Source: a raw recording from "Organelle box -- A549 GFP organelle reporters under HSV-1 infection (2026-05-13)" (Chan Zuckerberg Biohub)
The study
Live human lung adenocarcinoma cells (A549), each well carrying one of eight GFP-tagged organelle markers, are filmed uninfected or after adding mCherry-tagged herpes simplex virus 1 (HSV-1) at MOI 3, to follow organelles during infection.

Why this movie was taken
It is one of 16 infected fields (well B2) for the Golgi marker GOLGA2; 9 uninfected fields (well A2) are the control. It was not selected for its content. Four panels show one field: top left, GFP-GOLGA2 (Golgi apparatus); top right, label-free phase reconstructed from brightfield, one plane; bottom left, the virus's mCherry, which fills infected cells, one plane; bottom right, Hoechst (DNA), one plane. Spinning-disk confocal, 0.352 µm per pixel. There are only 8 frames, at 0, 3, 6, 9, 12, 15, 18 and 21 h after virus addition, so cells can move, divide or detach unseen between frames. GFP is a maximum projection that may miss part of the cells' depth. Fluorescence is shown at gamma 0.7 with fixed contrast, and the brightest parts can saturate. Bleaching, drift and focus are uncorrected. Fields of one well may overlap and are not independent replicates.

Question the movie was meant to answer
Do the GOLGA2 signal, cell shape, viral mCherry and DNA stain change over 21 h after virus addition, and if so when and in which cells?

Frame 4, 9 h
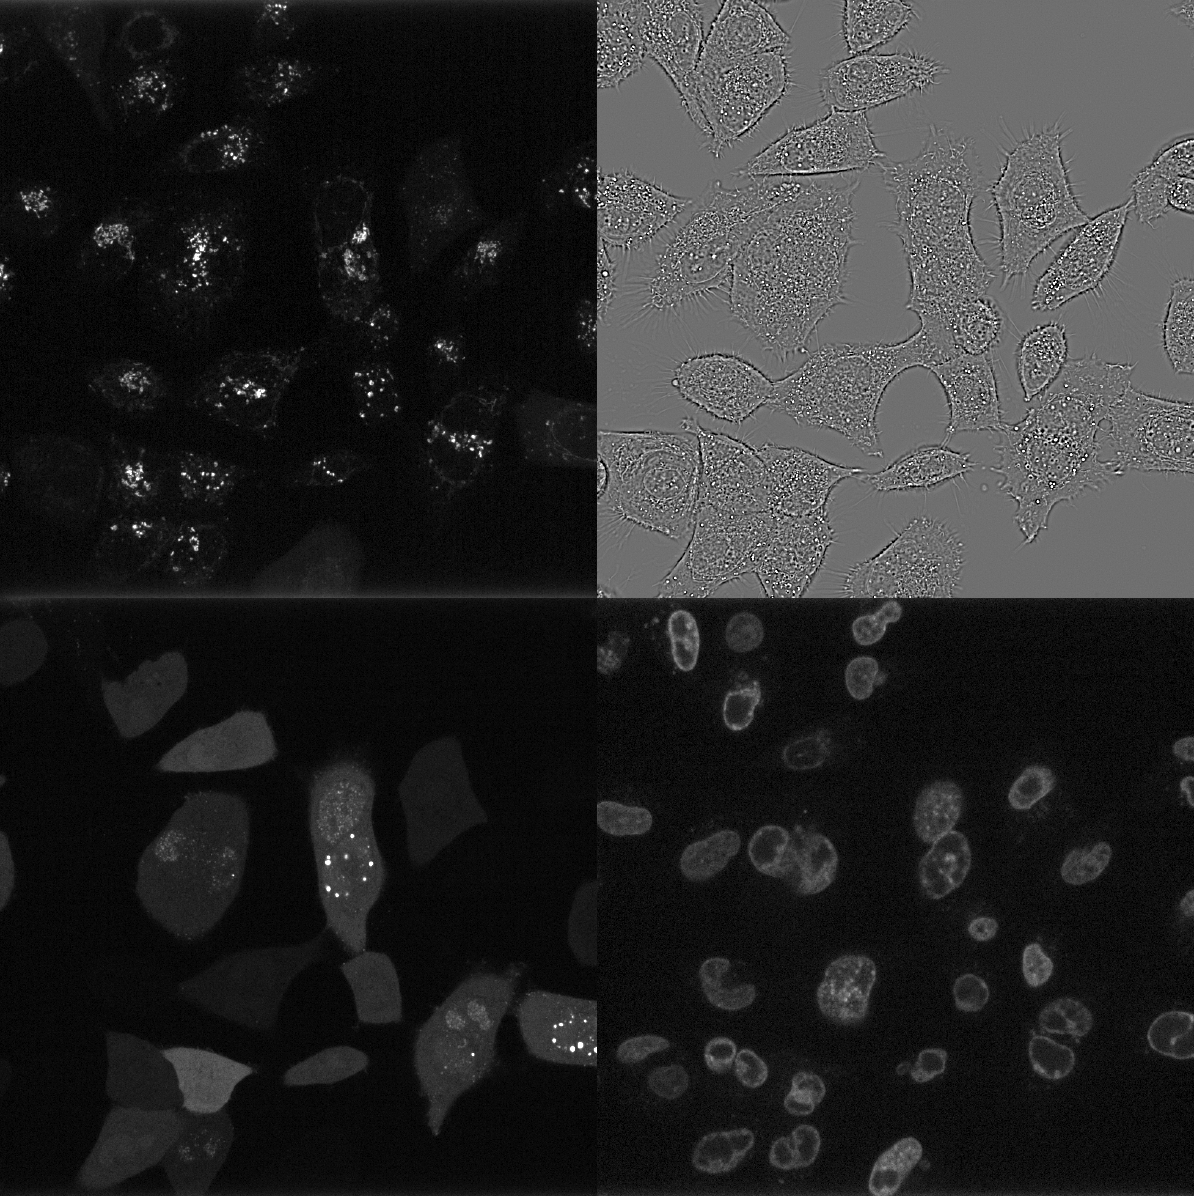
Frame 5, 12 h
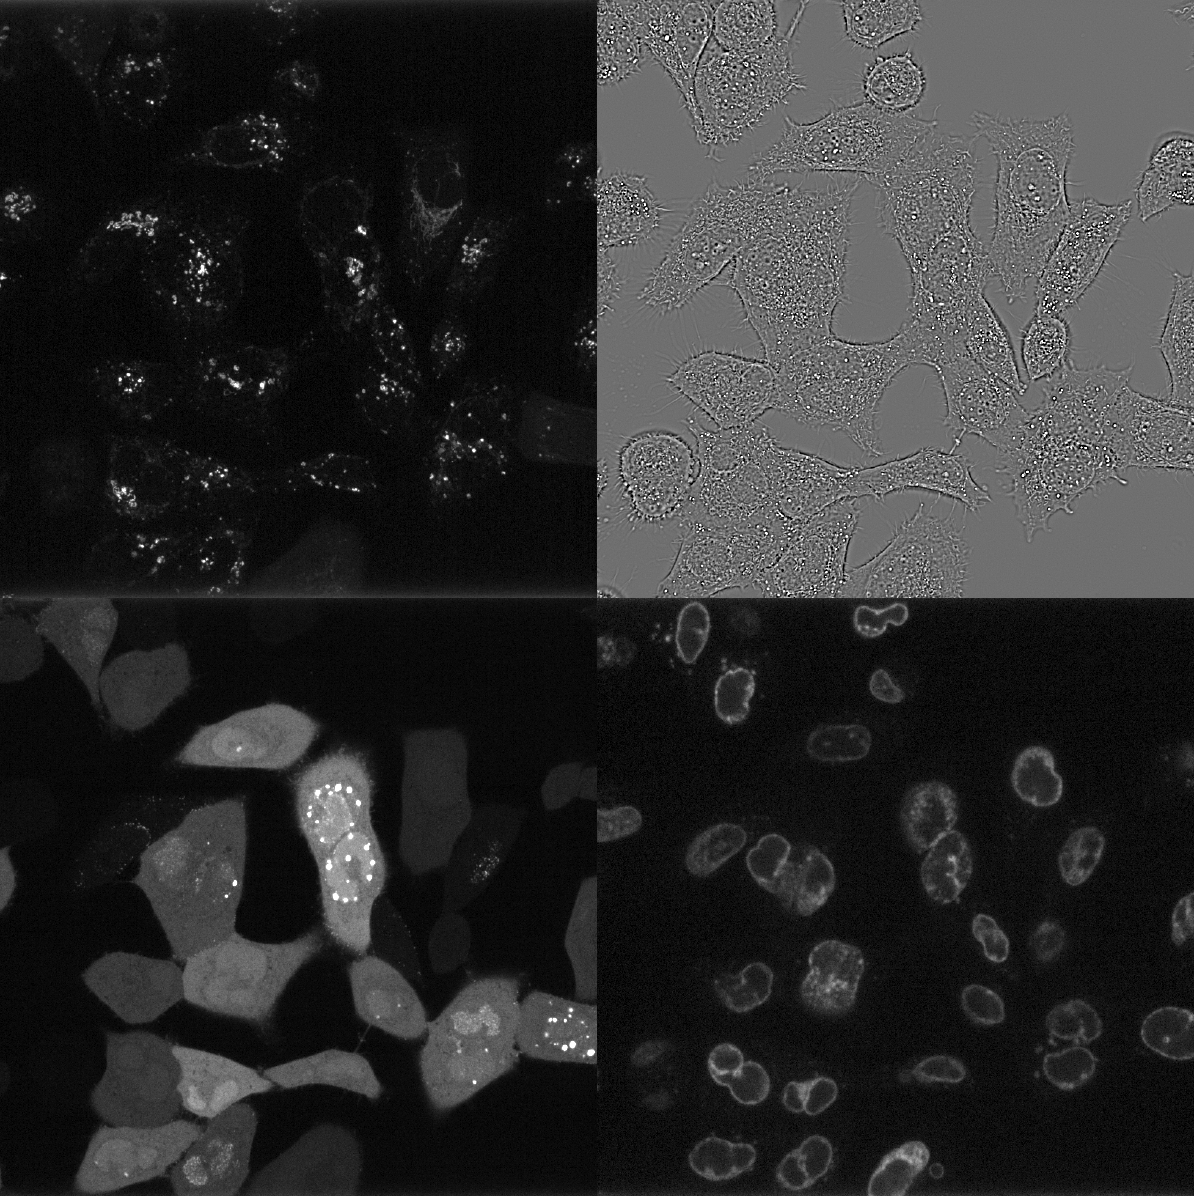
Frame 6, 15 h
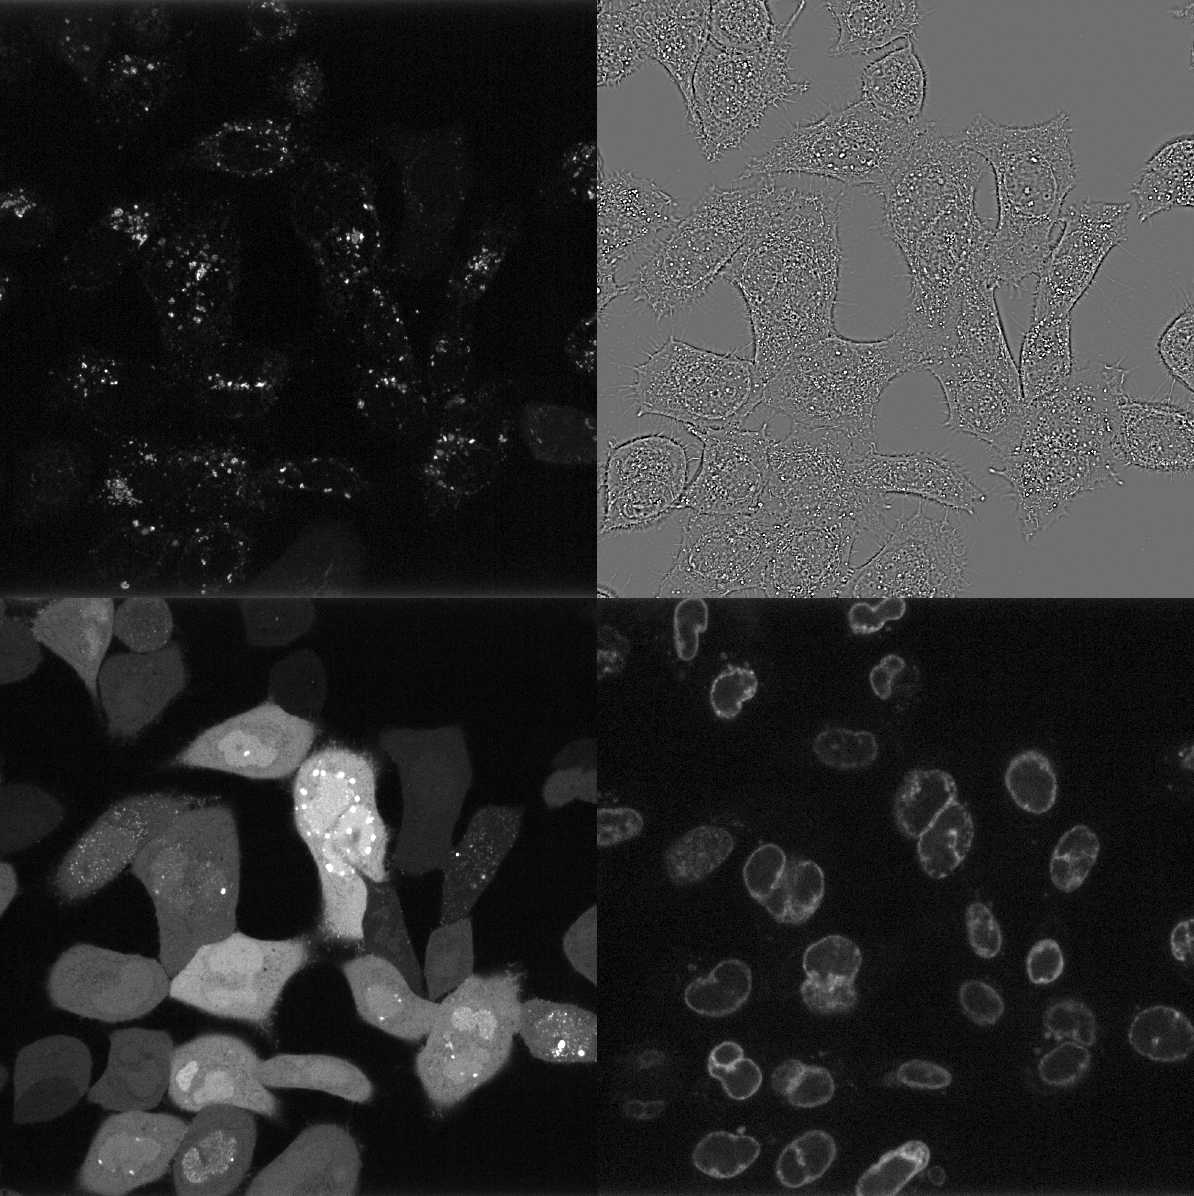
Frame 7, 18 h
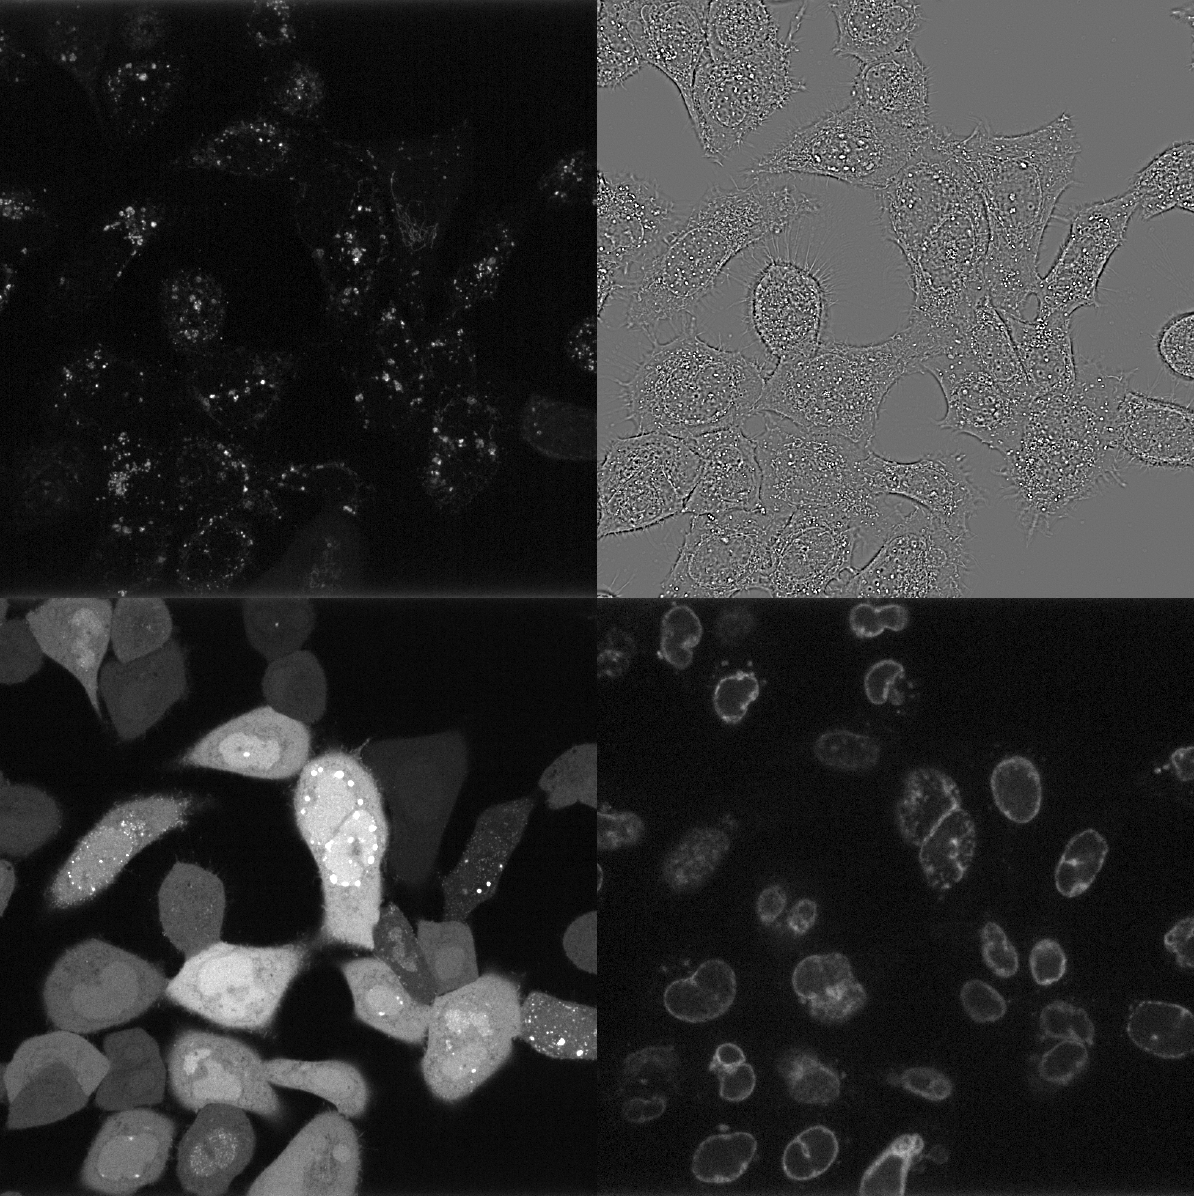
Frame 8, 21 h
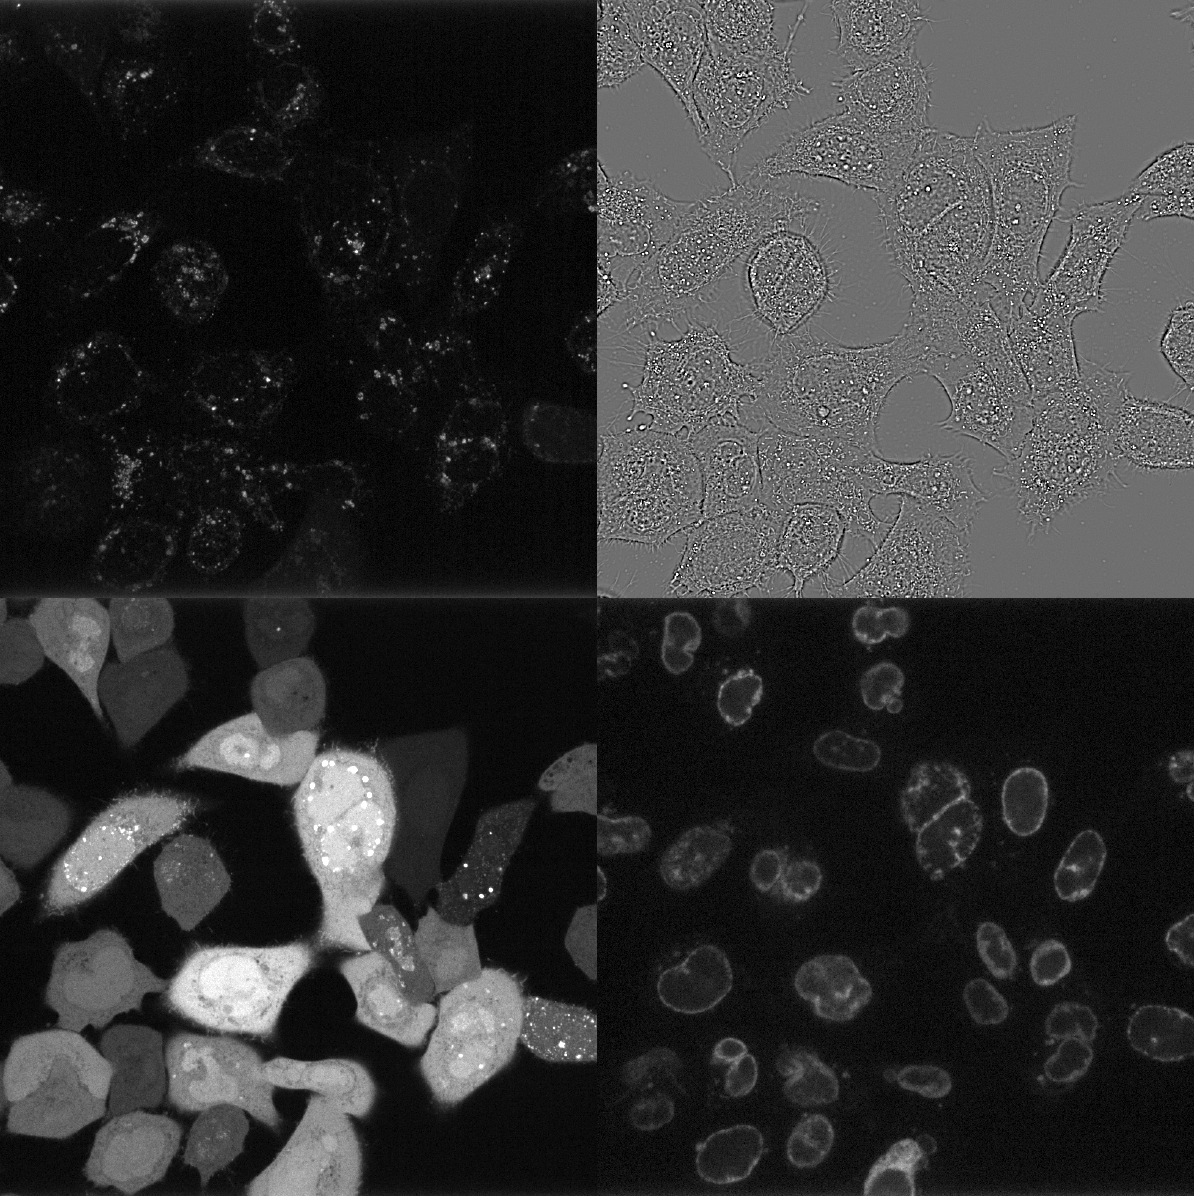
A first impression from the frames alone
MCherry puncta appear before bulk mCherry in late-infected cells next to bright neighbours. Seen: four cells carry discrete mCherry puncta while their diffuse signal is near background, and all fill with mCherry later. In two, puncta lie along the nuclear rim. Early-infected cells instead first show faint diffuse fill. Inference: the puncta could be tagged particles arriving from neighbours, which would make these cells second-round infections caught before gene expression. Early viral assemblies are the main alternative.

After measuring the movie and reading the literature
Red viral dots in cells barely glowing red
In a herpes-infected culture a minority of cells show small red dots while they are still only faintly red, and in one clear case the dots line the nucleus as arriving virus would, but whether they came from a neighbour or were made in the cell is untested.

A549 cells infected with mCherry-tagged HSV-1 were filmed every 3 h. The claim is that late-infected cells show red puncta before filling with red, perhaps because virus arrives from neighbours. The deciding tests (naming the tag, blocking synthesis in the recipient, fast 3D imaging) cannot be run on this movie.

The puncta are real but a minority pattern: 8 of 67 dim onsets in four infected fields of one well, 4 of 13 in the main movie. Two uninfected fields have no such cell or cluster. 'Near background' is too strong. The three 12 h cells are at 42-47 against a control median of 3, and among 215 infected cell-frames below 15 only one border location, in another movie, had four or more spots; it did not fill by 21 h. 'All fill' is also too strong: the cell right of the dim cell stays at 149-187, and the narrow binucleate cell is already strongly diffuse at 9 h.

The group is not uniform. In the cell right of the dim cell the foci are inside the nucleus and coarsen, which looks like protein made there. In the elongated cell, 9-10 of 14 spots sit on the nuclear edge, which holds 18-19% of the area; my first outline had merged two nuclei and was replaced. It then rises from 42 to 471 in 3 h. The slim cell also has rim spots, 8 of 11, but many follow its outer edge too. Most other cells tested lack clear rim enrichment. Incoming herpes capsids collect at the nuclear rim, so arrival is plausible.

Evidence for neighbours as the source is weak. Puncta cells tend to be nearer a bright cell (one-sided p=0.04, N=12, not independent). Against this, the increase with time is not significant, spots do not consistently face the neighbour, and expression has already begun. The inoculum left few spots: 2-6 per field at 3 h against 0-2 in controls, with a slight excess at 0 h, 5-13 against 2-3, although added spots of similar brightness were almost always recovered. I put arriving particles at 45% for the rim cells and new synthesis about equal.

mCherry is a single plane, so projection did not make the rim pattern; 3 h sampling may hide an earlier stage.

No paper accompanies the data. Particles of tagged VP26 virus moving to a neighbouring cell's nucleus, and nuclear aggregates, are already published. What is left is one clear cell, two at most, followed from rim dots to expression: a modest new case of a known kind.

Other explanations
1. Newly made tagged protein or capsids, with weak diffuse signal (about 45% for the rim cells; preferred for nuclear foci). For: diffuse signal already present; nuclear foci in other cells; inoculum hardly visible. Against: in the elongated cell 0 of 14 brighter spots lie deeper than 4 px inside the nucleus (3-6 of 26-27 when faint spots are included).
2. Particles, debris or filopodia of a bright neighbour lying on or under the dim cell (about 10% for the elongated cell, higher for the slim cell and B_2_6 border cell). For: slim-cell spots follow its outer edge; the B_2_6 dots are scattered beside a bright, fuzzy-edged cell. Against: in the elongated cell the dots trace the Hoechst outline on more than one side.
3. Noise, bleed-through or display artefact (under 3%). Against: two control fields, GFP test.
4. Mixed stock or variable aggregation of the tagged protein (untested). For: most dim onsets (59 of 67) are smooth. Does not by itself give rim position.

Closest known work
Nearest: PMC3432071 (opened). Tagged VP26 HSV-1; text and Fig. 3 caption say GFP-VP26 particles spread from transfected to neighbouring cells and were transported to the neighbour's nucleus, with incoming capsids at the nuclear rim; also tag-, cell- and time-dependent nuclear aggregates. Same: rim dots in a neighbour, nuclear foci. Differs: fixed Vero cells, known tag, no follow-up of the recipient in the passages read. Left as new: following one clear cell (two at most) from rim dots to strong expression, live; origin unproven.
PMC5773220 (opened): mCherry-VP26 inoculum capsids at nuclear rims at 4 h, fixed mouse fibroblasts. Same rim pattern; not neighbour-derived.
PMC9241892 (opened): live red-VP26 pseudorabies capsids reaching the nucleus; 3D counts for HSV-1. Inoculum, short times.
PMC11915863 (opened): mCherry-VP26 HSV-1 assembly and lateral spread in mouse skin, plus a free-mCherry strain. Passages read do not show puncta before expression.
PMC8673650 (abstract only): live motion of nuclear capsids.

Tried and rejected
- First rim test of the elongated cell used a mask merging two nuclei; a further version had the same fault and gave 10-36% on the rim against 23-26% of area. Both replaced by a check, whose outline was checked by eye.
- B_2_3 candidate: rim enrichment depends on thresholds.
- Hoechst centre-to-edge ratio as an infection clock: no difference between puncta and other dim cells (1.61 against 1.51, p=0.70). The upper-left nucleus's ratio at 9 h (3.19) is unreliable, as touching nuclei may be merged; by eye it already has a Hoechst ring.
- Polarity towards the bright neighbour: inconsistent.
- Projection and excerpting: mCherry is one plane, so projection did not make the rim pattern, but particles above or below may be missed. Reduced size and gamma 0.7 may weaken single-particle dots in the raw data before decoding; my added spots do not test that. Three-hour sampling cannot create dots but can hide an earlier diffuse or dotted stage.
- Links between frames use nearest nuclei and can swap cells.

